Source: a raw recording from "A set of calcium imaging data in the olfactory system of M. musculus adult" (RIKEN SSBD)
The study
The authors use in vivo two-photon GCaMP imaging in the adult mouse olfactory system, from sensory neurons to mitral/tufted (M/T) cells, to compare activity during nasal airflow and during odors.

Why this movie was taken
It is one of a series of short scans of the dorsal bulb in an anesthetized mouse, recording ongoing activity in M/T cell dendrites in glomeruli. No odor is listed; sniff times are unknown and no breathing trace is supplied. The indicator is GCaMP3 (brighter when calcium rises). Both panels show the same 509 x 56 µm strip, about 0.66 µm per displayed pixel. Top: lightly smoothed fluorescence, gray. Bottom: dF/F against the mean of the whole movie, 5 µm blur: black no change, red +12%, yellow +32%, white +60% or more, blue -10%, cyan -20%. Blue therefore means below this movie's average, not necessarily inhibition. Detector offset is not subtracted; motion and bleaching are not corrected. 120 frames, 0.061 s apart, 0.0 to 7.3 s. No structures are labelled.

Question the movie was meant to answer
Without a listed odor, does calcium in M/T dendrites change over time, where in the strip, and is there any repeating timing or difference between regions?

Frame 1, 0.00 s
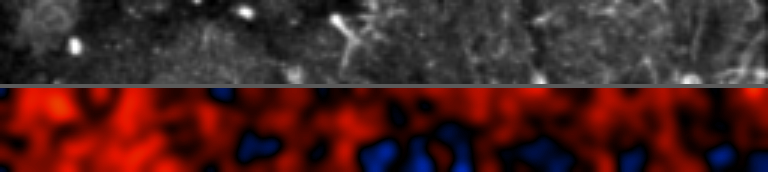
The mitral and tufted (M/T) cells of the dorsal olfactory bulb send apical dendrites into glomeruli, where each tuft collects input from sensory neurons sharing one odorant receptor. GCaMP3 reports calcium entering these dendrites during synaptic drive and spiking, though its slow decay blurs fast events. Finely textured neuropil, probably dendritic tufts, fills much of the strip, and a branched process near its middle looks like a dendrite dividing as it enters a tuft. The compact bright spots may be small somata or thick dendrites cut in cross-section, and the dim gaps probably hold unlabelled cells or vessels.

In other studies, nasal airflow alone can drive sensory neurons, partly through their mechanical sensitivity, and M/T cells can follow the breathing rhythm. With no odor listed, this scan asks whether such ongoing activity appears and whether neighboring glomerular regions share it.

At the start, calcium signal is modestly above the movie average over most of the strip, most consistently in the end holding the small, rounded tuft, while patches along one edge of the central and opposite regions sit below average. The dendrites may be late in a shared calcium rise, but early, unbleached indicator or tissue motion could also contribute, and one frame cannot show a rhythm.

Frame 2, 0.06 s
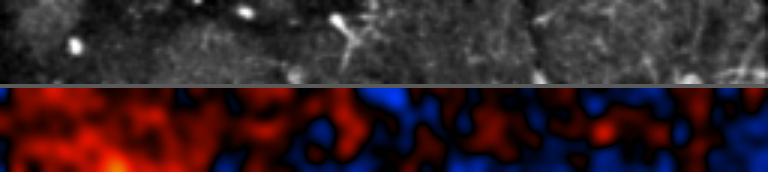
Calcium signal now differs along the strip. Dendrites in the end holding the small rounded tuft, and in the broad neuropil patch next to it, stay above the movie average in both frames, by about 4–9%, while from the branched dendrite to the opposite end the signal falls to a mix of slightly above and slightly below average. If this is neural, M/T tufts of different glomeruli are not rising and falling together, as expected if each follows its own receptor-specific input.

The drop beyond the branched dendrite is small, only 2–3% of baseline fluorescence. GCaMP3 usually takes a few hundred milliseconds to decay, so 61 ms could remove part of a calcium signal, and a change this small in one frame could equally be noise. The small tuft itself also loses nearly half of its elevation, from about +9% to +5%. A shared calcium rise that is now ending therefore remains possible but weak. The persistent elevation at the tuft end is the better candidate for activity, and early bleaching could still add to it.

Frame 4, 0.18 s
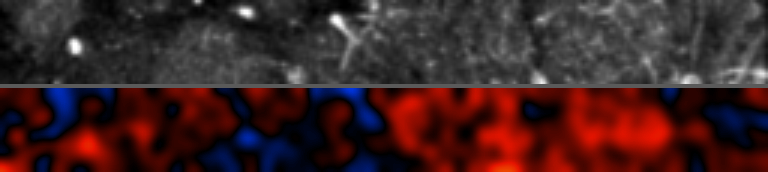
Calcium may now be starting to rise in M/T dendrites of the neuropil beyond the branched dendrite. The signal there was mixed until 0.12 s, then moved about 6% above the movie average almost throughout, on both sides of the dark gap, by 0.18 s. The rise largely spares the branched dendrite, the gap itself and much of the thin processes at the far end. Synaptic drive to dense tufts would probably look like this, and if so the two patches, perhaps separate glomeruli, are being driven together.

GCaMP3 can begin brightening this quickly, with rise times near 60 ms in beating heart cells (PMC4630588), but one frame cannot separate an onset from a focus shift. A real response should persist or grow over the next few frames.

The elevation at the small-tuft end has faded in steps, from about +9% to zero over 0.18 s. That gradual loss is a little faster than GCaMP3 usually decays, but not far outside it. It could be the tail of earlier calcium, or early, less-bleached indicator, since other scans of this series also begin above their own average. The two ends changing in opposite directions argues against uniform bleaching alone, but tissue tilt could still produce it.

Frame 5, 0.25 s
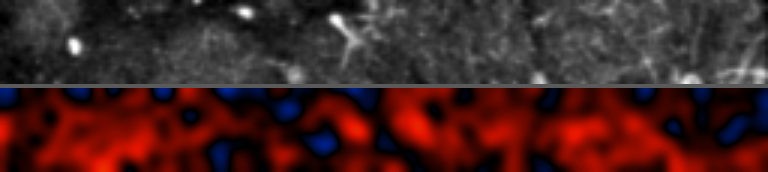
The rise in the neuropil beyond the branched dendrite has lasted a second frame without growing: M/T tufts on both sides of the dark gap remain modestly above the movie average, but more patchily. GCaMP3's slow decay would carry a real calcium rise across 61 ms, so this fits weak synaptic drive, though two frames are not yet a response.

Signal at the small-tuft end has come back up, leaving most of the strip slightly elevated. I would not call this a second activation. Its strongest part lies largely in the dim tissue between the compact bright spot and the broad neuropil patch, where few labelled dendrites are visible and small intensity changes give large dF/F. That end has now fallen and recovered within about 0.2 s, which looks more like noise or slight movement than dendritic calcium. The opposite changes at the two ends that I noted at 0.18 s have not held, so they are poor evidence for glomerulus-specific timing, and early, less-bleached indicator could again explain part of the widespread elevation.

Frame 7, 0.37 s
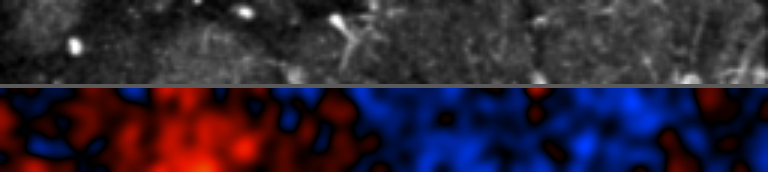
M/T dendrites in the broad neuropil patch between the small-tuft end and the branched dendrite may be starting a calcium rise. Their signal, only weakly and patchily elevated at 0.31 s, is now about 8% above the movie average and fills much of the patch. This elevation lies over labelled neuropil, so it is a better candidate for synaptic drive to one glomerulus than the earlier one in dim tissue.

Beyond the branched dendrite, the neuropil on both sides of the dark gap was already falling at 0.31 s and is now about 4% below average almost throughout. The two frames together took away about 10% of baseline fluorescence, most of it in the last one, which is quick for GCaMP3 unless the dendrites carried a sizeable standing calcium signal. Fine processes there have dimmed with their surroundings, which either falling calcium or a focus shift would do. Inhibition need not be invoked. The drive I proposed at 0.18 and 0.25 s was at best brief.

Tissue tilt could produce both changes. If the patch is truly active, its signal should outlast the next few frames.

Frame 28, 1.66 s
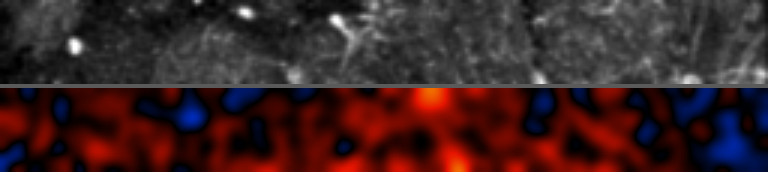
M/T dendrites in the neuropil beyond the branched dendrite are in another high phase of a rhythm that has now repeated five times, with peaks at 0.18, 0.55, 0.92, 1.29 and 1.66 s. In the latest swing, the patch past the dark gap was elevated at 1.29 s, sank over about 0.24 s to about 9% below the movie average at 1.53 s, and recovered within two frames. This patch dipped deepest, while the small-tuft end changed little. Its rises are shorter than its falls, as GCaMP3 would make them, and about 0.37 s per swing falls within the 2–4 Hz breathing of anesthetized rodents (PMC7378796), so airflow-driven input is possible. Breathing also moves the brain, so a focus shift remains a rival, although the small-tuft end lies in the same tissue and does not join in.

One site low in the near patch, between the branched dendrite and the gap, has stayed about 10% above average since 1.16 s while its surroundings dipped, perhaps slower calcium in a few dendrites. The broad patch held its rise of 8–9% from 0.37 to about 0.5 s and lost it by 0.7 s, as one brief calcium transient might.

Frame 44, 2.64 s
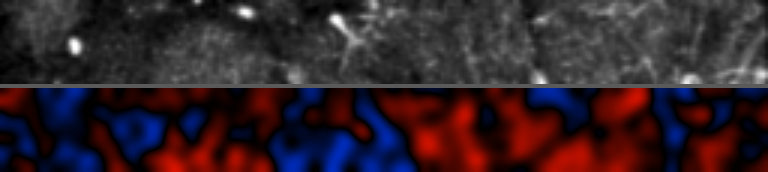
M/T dendrites beyond the branched dendrite are again modestly above the movie average, within a recurring swing rather than a lasting rise. Both patches there peaked at 1.96 and 2.33 s, fell to average or below by 2.52–2.58 s, and are rising now, about 0.31 s after the last peak. The near patch lost its 2.33 s elevation over about four frames and both patches regain theirs in one or two, so the fast-rise, slower-fall shape noted at 1.66 s holds, as expected if breathing-linked calcium is filtered by GCaMP3.

The broad patch does not share this swing. It brightened once, to about 5% above average at 2.52–2.58 s while the other patches were low, but it had no matching rise during their dip at 2.2 s. One such event could be separate input to another glomerulus or noise, and it is too little to show an opposite phase. Slight tissue tilt could also contribute.

The site low in the near patch kept its elevation until about 2.4 s, roughly 1.2 s in all, and has now faded. A slower calcium change in a few dendrites would fit, as would a process passing through focus.

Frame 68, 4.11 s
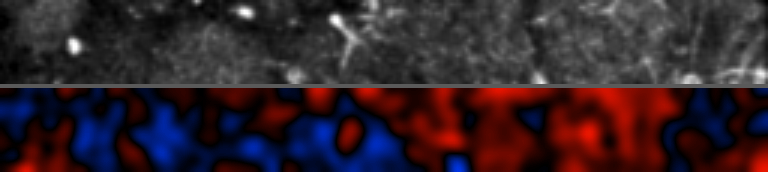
The small tuft produces the clearest isolated event so far. Its core brightens from near average to about 13% above it within two frames, by 2.88 s, holds there until 3.00 s, and fades through 3.06–3.19 s to near average by 3.3 s. The rise stays largely within the tuft, and the compact bright spot beside it changes little. An abrupt onset with a slower decay confined to one tuft fits a calcium transient in the M/T dendrites of one glomerulus, perhaps a burst of input or spiking, though local movement cannot be excluded.

Beyond the branched dendrite the recurring swing continues without a sustained rise. Both patches started elevated at 3.74 s, fell below average by 3.93 s and recovered by 4.11 s, again about 0.37 s. They peak together, and the far patch takes about four frames to fall and two to rise, which suits GCaMP3. Breathing-linked motion could still add to it.

The branched dendrite's lower stem behaves differently. It was about 10% below average near 2.94 s, rose above average at 3.43 s, peaked near +15% at 3.86 s, stayed high through the neuropil dip, and is now fading. That slower course could be calcium in one M/T dendrite. Slow focus drift could mimic it, because the stem started well below average.

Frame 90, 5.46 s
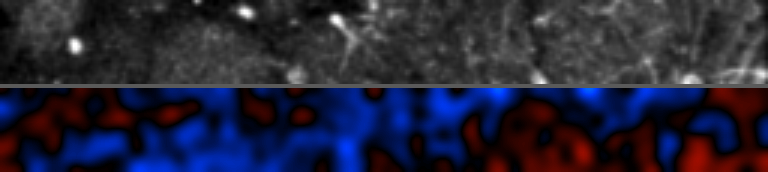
M/T dendrites beyond the branched dendrite still swing together, now around a lower level. Part of the near patch was already below average at 5.21 s, both patches were lowest, about 8% below, at 5.34–5.40 s, and recovery at 5.46 s begins on both sides of the dark gap, last beside the branched dendrite. Neuropil there may be following the same rhythm with a delay, as another glomerulus with a later breathing phase would. The high phase at 5.15 s only reached a mixed level, unlike the clear elevations at 4.47–4.54 and 4.78–4.84 s. Weaker ongoing drive is possible, but bleaching or focus drift could do the same. The quick recovery does not by itself favor motion, because GCaMP3 can rise within one frame at this rate.

The branched dendrite's lower stem rose again to 7–9% above average at 4.47–4.60 s, together with neuropil around its fork, and is now below average. A second calcium transient in the dendrite and its neighbors would fit, as would drift. A small spot on the process beside the gap was above average from 4.78 to 5.27 s and then stayed near average while its surroundings dipped. Slow calcium could do this, as could that process coming into focus.

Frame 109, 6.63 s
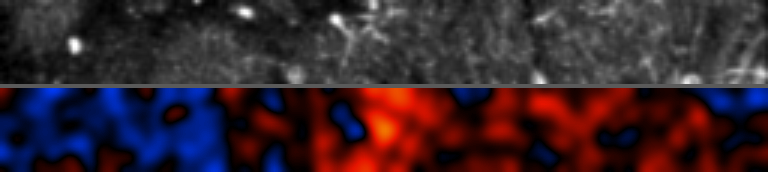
M/T dendrites beyond the branched dendrite are again in the high phase of their swing, and a spot at the near patch's edge, beside the branched dendrite, reaches roughly +20%, while the patch as a whole is about +5%. The lower level at 5.46 s was not steady bleaching or a lasting loss of drive, since the far patch was back to about +9% by 5.52 s. Signal in the far patch was elevated at 6.26 s, both patches were lowest by 6.44–6.50 s, and both rose within two frames, again about 0.37 s per swing. The two patches peak together, so they probably share the timing of their input.

Stronger breathing-locked input to a few tufts beside the branched dendrite could brighten GCaMP3 over two frames. Local movement against that bright dendrite is the main alternative. Its lower stem did not dip with the neuropil and rose as the neuropil recovered, so it does not simply copy the neighboring patches. The small-tuft end remains at or below average, without a matching rise. The broad patch rose briefly to about 5% above average at 6.13 s, while the other two patches were low, and has since fallen below average.

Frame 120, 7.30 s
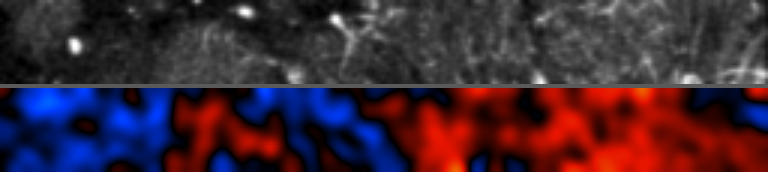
M/T dendrites beyond the branched dendrite end the movie in another high phase of their swing, with no lasting activation. Both patches peaked at 6.99 s, began falling together by 7.05 s and were lowest near 7.18 s. Both were again well above the movie average at 7.30 s, the far patch at about +9% after rising within one frame, and about 0.31 s after the previous high. This slower fall and abrupt rise fits sniff-locked GCaMP3 signals.

The branched dendrite's lower stem stays within a few percent of average throughout this last swing, so it gives no sign of either a dendritic transient or a clear focus shift.

The broad patch brightened to about 4–5% as the far patch dipped and stays partly elevated, so its independence remains possible but unproven. The small-tuft end stayed low, about 6% below average. Overall, the glomerular patches differ sharply: the same roughly 0.36 s rhythm fills the two patches beyond the branched dendrite and is nearly absent from the small tuft and broad patch, although all lie in the same moving tissue. That pattern favors airflow-driven input to particular glomeruli. Without a breathing trace or motion correction, breathing-linked movement cannot be excluded.

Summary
M/T cells receive glomerular input from sensory neurons that, in other studies, respond to nasal airflow as well as odor, and GCaMP3 reports the resulting dendritic calcium. Here the neuropil beyond the branched dendrite brightens and dims repeatedly. The far patch shows about 20 swings from 0.2 to 7.3 s, averaging 0.36 s (2.8 Hz). The brief rise at 0.18–0.25 s is therefore an early high phase, not an isolated response. Highs are strong near 0.9, 2.7, 3.4–3.7, 4.5, 5.5 and 7.3 s, and weakest at 5.15 s.

The near patch peaks with the far patch in almost every cycle. The rhythm swings signal by about 10% in the far patch and 7–8% in the near patch, but is not detectable in the small tuft or broad patch. Rises take about two frames and falls about four, a shape GCaMP3 could produce. Separately, the small tuft has one transient, to about +13–15% at 2.88–3.00 s and gone by 3.3 s, and a site low in the near patch stays elevated from about 1.2 to 2.4 s. No whole region shows a lasting activation. The small-tuft end slides from above average at the start to below it by 7.30 s.

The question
Yes for timing and place, only partly for cause. Fluorescence repeats about every 0.36 s and differs sharply along the strip: both patches beyond the branched dendrite take part, while the small tuft and broad patch do not. The rate fits breathing in anesthetized rodents (2–4 Hz, PMC7378796), where most glomeruli carry sniff-locked input. The tissue also shifts sideways by about 0.06 µm either way at this rhythm, but most at the small-tuft end, where the brightness rhythm is absent, and least around the far patch, where it is strongest. Three other scans of the series show a 2.7–2.8 Hz rhythm, also concentrated in particular patches of neuropil. Together these favor airflow-driven dendritic calcium in some glomeruli over simple movement. They do not prove it, because no breathing trace is available and movement in depth was not measured. Fine processes brighten along with the neuropil around them, so their changes in sharpness cannot decide between the two.

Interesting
1. The rhythm's timing is steadier than its size. Sniff depth or network state could change M/T drive without changing breathing rate, but variable tissue displacement could do the same. Confidence in the varying size is moderate to high, in a neural cause moderate. Recording airflow with a calcium-insensitive red reference, then bypassing or blocking the nostril, would test this.

2. Neuropil beside the branched dendrite follows the far patch by roughly 60 ms in the early, middle and late parts of the movie, while the near and far patches stay in step. Glomeruli with different breathing phases could do this. However, the delayed tissue brightens nearly in time with the sideways shift, as does dim tissue near the small tuft, so confidence is low. Motion-corrected recording with a breathing trace would help.

3. The small tuft's transient at 2.88 s rises abruptly and decays over about 0.3 s without a matching event in the other patches. It is the best candidate for spontaneous calcium in a single glomerulus. Confidence is moderate, because it occurred once. Longer recordings with short z-stacks would show whether it recurs and whether the tuft's slow decline is bleaching, drift or loss of drive.

